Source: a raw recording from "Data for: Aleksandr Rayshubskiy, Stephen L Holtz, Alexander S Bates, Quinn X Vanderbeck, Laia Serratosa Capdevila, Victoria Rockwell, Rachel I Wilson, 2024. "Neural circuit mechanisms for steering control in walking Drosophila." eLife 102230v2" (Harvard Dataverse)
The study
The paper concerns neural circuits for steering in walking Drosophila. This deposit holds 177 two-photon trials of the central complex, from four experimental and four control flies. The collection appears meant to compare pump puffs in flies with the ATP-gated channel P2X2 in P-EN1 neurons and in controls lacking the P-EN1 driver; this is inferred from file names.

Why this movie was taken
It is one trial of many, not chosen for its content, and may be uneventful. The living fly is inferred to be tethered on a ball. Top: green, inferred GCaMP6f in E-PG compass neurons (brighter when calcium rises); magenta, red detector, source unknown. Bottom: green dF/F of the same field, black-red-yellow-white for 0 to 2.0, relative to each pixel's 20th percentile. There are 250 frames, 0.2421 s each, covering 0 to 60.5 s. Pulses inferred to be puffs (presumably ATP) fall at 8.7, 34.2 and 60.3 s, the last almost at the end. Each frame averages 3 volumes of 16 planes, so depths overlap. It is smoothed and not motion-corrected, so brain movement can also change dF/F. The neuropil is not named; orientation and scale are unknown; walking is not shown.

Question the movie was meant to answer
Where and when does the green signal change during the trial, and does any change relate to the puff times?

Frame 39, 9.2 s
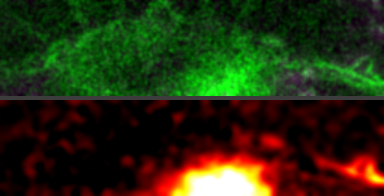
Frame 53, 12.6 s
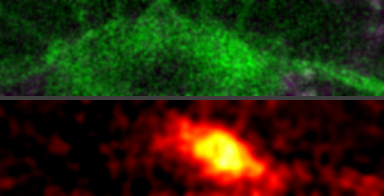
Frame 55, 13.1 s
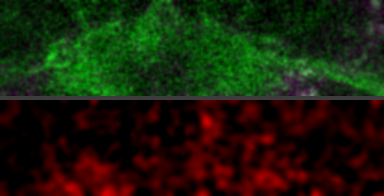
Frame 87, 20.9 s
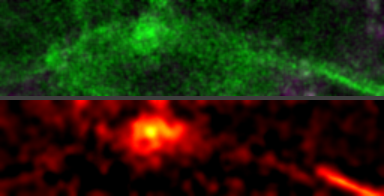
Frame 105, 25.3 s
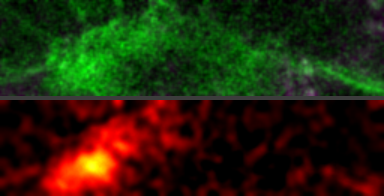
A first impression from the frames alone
After each puff the E-PG bump works back by the apex to the flank it was knocked off, possibly a goal-restoring response. Seen: at both testable puffs the bump left the flank away from the lateral fibre, appeared low on the fibre side, and later regained the apex and the original flank. The return was slow after the first puff (apex by 20.9 s, flank by 25.3 s) and faster after the second (apex by 40.1 s, original flank active by 41.3 s). Established: flies can hold a goal heading and turn to correct an imposed compass error. Inference: part of the inward drift and return may be the fly steering the bump home rather than ATP washing out. The differing return times fit behaviour better than fixed drug clearance. Free wandering of the bump could look the same, and walking is not shown.

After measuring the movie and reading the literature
Compass bump jumps after puffs, later wanders back
After each puff, activity in the fly's compass neurons jumped across the ring and later reappeared on its original side, as the source paper reports, but the return was no more reliable than after unprompted moves, so this movie cannot show the fly steered it back.

The test this idea needs, whether the fly turned as the bump came back, cannot be run: walking is not shown. A substitute, comparing returns after puffs with returns after unprompted departures, came out with no difference.

The jump is firm. Before each of two testable puffs the compass bump was on or near the flank away from the fibre; within one or two frames it was low on the fibre side and much brighter. All 13 measured puffs in four movies of this fly gave a fibre-side rise above 1.0 dF/F; none of nine in one control did, on any part of the visible ring. That is one fly per genotype.

The return is looser than described. After puff 1 the bump slid inward, collapsed, lingered faintly, and re-formed at the apex at about 20 s without visibly crossing the fibre flank. It touched the original flank at 16.5 s but never met a strict phase criterion. After puff 2 it moved through the apex, and the original flank was faintly active at 7.2 s before the apex resumed. Apex-first return occurred in 3 of 12 testable puffs starting from that flank; 9 of 12 reached the flank first, in 1.4-3.5 s. The title's general 'by the apex' therefore fails outside this movie.

Did the puffs provoke a special homing? By the strict criterion 11 of 13 returned, against 86% of non-puff reference frames from which the bump also left. Fibre-to-flank times were 2.7 s after puffs and 1.9 s otherwise, p=0.15. This cannot rule steering out, since goal-seeking would also follow unprompted departures, and the samples are small.

Could the imaging make it? Brain motion is excluded at the jumps and the apex re-formation. But the movie averages three volumes and 16 overlapping depths, crops the lower ring, and samples at about 4 per second. Two-place activity in frames 169-173 could be a moving bump blurred in time or depths superimposed, and the 'missing' passage after puff 1 could be a fast or out-of-field one. The dF/F baseline is each pixel's own, so bump strength at different places is not strictly comparable. These limits could create an apparent route, not the time-locked jump.

The source paper, PMC12279373, already states the proposal: ATP evokes a bump jump, then a compensatory turn returns it, in 40% of trials, with variable delay; control jumps return 35% of the time. Its usual manoeuvre at 1.0-1.5 s is earlier than either return here. Nothing new remains beyond one loose, slow example. I score it low.

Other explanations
1. Goal-restoring turn (about 30% in this movie). For: the paper finds turns bring the bump back in 40% of trials with variable delay. Against: untested here; +7.2 and +16.5 s are far later than its usual 1.0-1.5 s for the manoeuvre; puff 1 fails the strict criterion; no excess over baseline.
2. Free or loosely goal-related wandering (about 60%). For: returns as common without puffs. Time from fibre side to the opposite flank after a recent dwell there: median 2.7 s after puffs (11 of 12 returned) and 1.9 s otherwise (13 of 14), Mann-Whitney p=0.15; p 0.14-0.25 at thresholds 0.20-0.35 (an earlier looser version gave 2.7 vs 2.2 s, p=0.23). Caution: small, censored, one fly, and one 'non-puff' event (t18, 13.6 s) began 0.3 s before a puff. Against: a null result does not prove no difference, and the three slowest returns are all puff-evoked.
3. ATP washout or ring relaxation as main cause (about 10%). For: the bright flare lasts only about 2-5 s; the fast 1.4-3.5 s returns in t07 and t22 could partly be this. Against: in trial 24 the bump does not resume its old position when the flare ends.
4. Imaging artefact (<5% for the jump; see full report for the route).

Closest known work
PMC12279373 (opened) is the nearest: same deposit, manipulation, readout and hypothesis, with ball rotation and DNa02 recording. Nothing is left as new except the description of this one trial.
Green et al. 2019: cited in PMC12279373 as the prior report of P-EN1-evoked jumps and compensatory turns; not found in my search, not opened.
PMC10881397 (passages read): flies correct 90/180 deg jumps of the visual environment; same corrective behaviour, visual instead of P-EN1 perturbation.
PMC10881393 (abstract opening only): goal versus heading comparison circuit.
PMC5440168 (abstract opening only): turn-encoding cells that shift the compass.

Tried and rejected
- Turning before or during the return: the required test; cannot be run (no walking data).
- Return rate against a baseline conditional on having left: run; no excess (11/13 vs 86%). The earlier unconditional baseline (85-91%) was inflated by frames that never left, and is replaced.
- Phase fidelity by shuffling pre-puff phase: not useful; 12 of 13 usable puffs began on the same flank.
- Control jump elsewhere on the ring: any-sector rise tested, 0 of 9.
- Brain motion: rejected for jump and apex re-formation.
- Variable return time as evidence for behaviour: not decisive; wandering varies too.
- No-puff trial t32 as wandering control: weak; fibre-side mostly, bump undetected in 47% of frames.

